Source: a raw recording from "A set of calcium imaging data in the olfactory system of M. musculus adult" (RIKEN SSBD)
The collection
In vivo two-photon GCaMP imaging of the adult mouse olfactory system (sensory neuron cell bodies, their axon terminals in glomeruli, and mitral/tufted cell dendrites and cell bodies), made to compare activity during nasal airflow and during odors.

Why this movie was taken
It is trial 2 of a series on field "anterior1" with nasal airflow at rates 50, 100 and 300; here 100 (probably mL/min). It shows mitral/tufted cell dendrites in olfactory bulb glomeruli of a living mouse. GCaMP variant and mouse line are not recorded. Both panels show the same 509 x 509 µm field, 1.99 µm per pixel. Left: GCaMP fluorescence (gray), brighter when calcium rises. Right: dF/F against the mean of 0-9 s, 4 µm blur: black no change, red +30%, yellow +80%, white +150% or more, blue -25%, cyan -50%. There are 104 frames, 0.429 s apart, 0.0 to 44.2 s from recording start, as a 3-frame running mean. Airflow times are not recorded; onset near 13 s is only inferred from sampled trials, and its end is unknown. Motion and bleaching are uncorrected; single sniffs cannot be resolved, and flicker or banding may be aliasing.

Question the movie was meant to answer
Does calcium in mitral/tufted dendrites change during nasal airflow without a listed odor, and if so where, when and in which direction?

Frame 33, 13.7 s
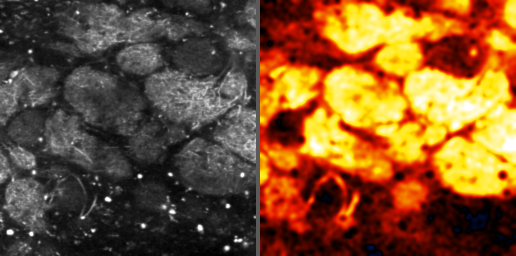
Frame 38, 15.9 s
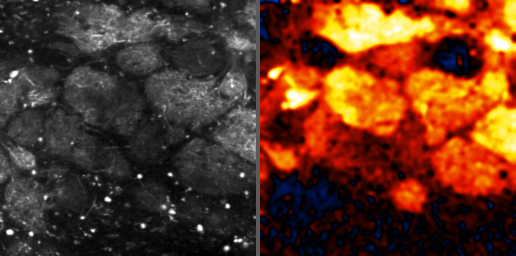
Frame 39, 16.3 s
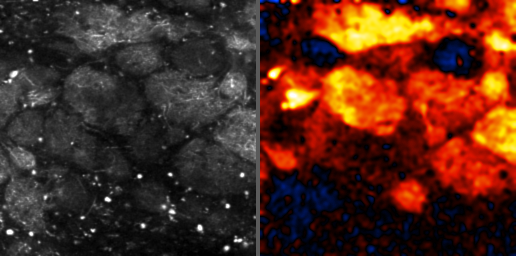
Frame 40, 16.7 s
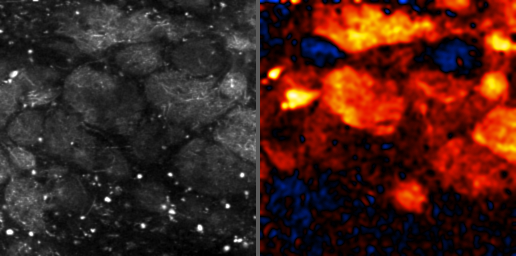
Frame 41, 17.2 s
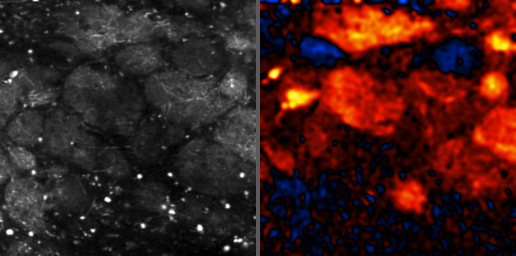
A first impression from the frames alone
Tuft groups active after the collapse are mainly ones the airflow response spared or suppressed. At 13.7-15.0 s these four places stay near baseline while most of the field is strongly excited; the ringed glomerulus and the dim territory later dip. From about 24.9 s the late round glomerulus, the ringed glomerulus and the small outlying one show weak excess calcium, and the dim territory overshoots by about 5%. The notes treat these one by one. Together they suggest an off ensemble roughly complementary to the on ensemble. Inhibition from active glomeruli, then disinhibition or rebound firing of external tufted cells, could produce it. The larger oval is an exception because it stays low, and the isolated glomerulus is active in both periods, so the rule is not absolute.

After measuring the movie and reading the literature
Some glomeruli light up around when air stops
In one mouse's smell center, two dendrite clusters that barely responded to a stream of air became active for about ten seconds around the time the air response ended, in all six recordings checked, and two others did so less reliably, but these places are not a true mirror image of the clusters that responded to the air.

The tests that would settle cause could not be run: there is no trial without airflow, no varied flow duration, and no breathing or sensory-input record. The rule the reader proposed, an off ensemble complementary to the on ensemble, came out against: early and late responses are significantly anticorrelated in only 1 of 6 trials, with hand-drawn areas or with 41 automatic segments, and the trend vanishes without the four chosen sites.

What is seen is narrower. When air flows, most mitral/tufted tufts brighten strongly, then fall back. In frames 59-83 the late round glomerulus (+22% in this movie) and the small outlying one (+16%) are raised in 6 of 6 trials, also after subtracting local seam light. The ringed glomerulus and the dim territory are raised in 4 of 6; with seam subtraction in 5 and 3 of 6. The late map repeats between trials (r 0.73-0.93) and the pre-flow map does not (-0.30 to 0.21). Drift is at most about 0.25 pixel and bright puncta change under 1%, except +2.1% in 300_2. Three-frame averaging cannot make a ten-second rise.

The early description needs correcting: the dim territory rises 44% at first, perhaps from neighboring light, and the late round one 15%. A weaker statement survives: late-active segments are over-represented among the weakest early responders in 4 of 6 trials. But several weak responders never rise, the isolated glomerulus is active in both periods, and at rate 300 some strong responders stay high.

Timing is suggestive, not decisive. The late round half-rise is at 24.0-25.7 s in all six trials, near the fall of excitation elsewhere (23.2-24.0 s at rates 100 and 300). Yet it first leaves baseline at 21.9-23.6 s, the outlying site starts at 18-20 s in two trials, and the dim territory only at 28-33 s. A fixed delay from onset is therefore open.

Mechanism is untested. Release from inhibition fits the outlying site at rate 300, but dips do not predict rises: the late round one never dips and rises most, while the oval and bottom-left dip and do not rise. At rate 50 the strong responders are at baseline by 17-22 s, well before the late rise. Changed sensory drive is at least as likely.

The nearest paper opened, PMC13066794, reports anticorrelated odor OFF ensembles in the same dendrites. What is left as new is late activity around the end of an airflow response, in one field; the probable source paper could not be read.

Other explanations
1) Changed sensory drive near flow end (ambient or self odor returning, or the mouse's own breathing), about 0.35. For: slow rise, no need for a dip, same time at rate 50 although on-activity had collapsed. Against: rise may begin before flow end; no input or breathing record. Untested.
2) Slow response with fixed delay from flow ONSET, or recruitment during flow, about 0.3. For: constant clock time; late round above 2 SD from 21.9-23.6 s; outlying +14% already in frames 43-54 of the main movie and +4 to +10% in the other rate 50-100 trials. Against: at 300 the outlying site stays at -13% until 23.2 s and is +10% at 24.0 s.
3) Spontaneous slow activity, about 0.05. Against: pre-flow maps do not repeat.
4) Focus, motion, blood volume, bleaching or display, about 0.05 for the two strong sites and about 0.3 for the 5% dim-territory change, which fails seam subtraction in 3 of 6 trials. Puncta rise 2.1% in 300_2; local blood-volume change not excluded.
5) Reader's selection made the 'complementary ensemble': supported for the general rule (1 of 6 trials significant; trend gone without the chosen sites), not for the low-responder enrichment, which recurs with automatic segments in 4 of 6. Also against complementarity: isolated glomerulus active in both periods; in 300_2 Nest +16%, TR +8%, BigR +9% are strong early and high late.

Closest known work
Nearest: PMC13066794 (iScience 2026; opened, passages): two-photon imaging of mitral/tufted dendrites in mouse glomeruli; ON and OFF ensembles nearly mutually exclusive and anticorrelated, lasting seconds. Same: cell compartment, post-stimulus activity in different glomeruli. Differs: 5 s odors in constant room air, hundreds of glomeruli; here airflow is the stimulus, one field, and anticorrelation is not found. Left as new: reproducible late activity around the end of an airflow-only response.
PMC3578271 (2013; opened): OFF responses shown by varying odor duration; 2% of 91 glomerular regions OFF, 11% inhibited; rebound firing in 4 of 7 inhibited neurons. Differs: odor, juxtaglomerular neurons, and the duration test that is missing here.
PMC11908152 (2025 preprint; opened): excitation and suppression scale together with odor concentration; nothing on airflow end in passages read.
PMC7378796 (2020; opened): sniff locking; cites Iwata 2017 for artificial airflow.
PMC8691435 (honey bee, clean-air pulses; NOT opened, abstract only): complex glomerular responses to air in another animal.

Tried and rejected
General negative early-late relation: hand areas, seam-subtracted, 41 automatic segments, 392 tiles; 1 of 6 trials significant at most in each area set. Hold-late relation: nothing clear, borderline in 100_1. Dip as predictor of later rise: fails. Seam subtraction as a measure of early response: overcorrects, because the seam rises 8-141%. Shift, repeated frames, saturation, global brightness: do not explain the two strong sites. Averaging: the 3-frame running mean blurs about 0.4 s and cannot make a 10 s rise, but limits onset timing; 8-bit display values (site baselines about 37-56 of 255) and the unsubtracted detector offset make percentages approximate; the still-frame excerpt did not create the late rises, but picking four places helped create the 'complementary' impression. Rate scaling: 300_2 is larger for late round and outlying, ringed also, but one trial per other rate, and the dim territory is opposite. My first version said only the dim territory dips; the ringed one also dips (6 of 6). Script failures: a check (module), a check (stopped at isolated area; completed in 16, 20). 300_3 and 300_4 not opened (limit of five).

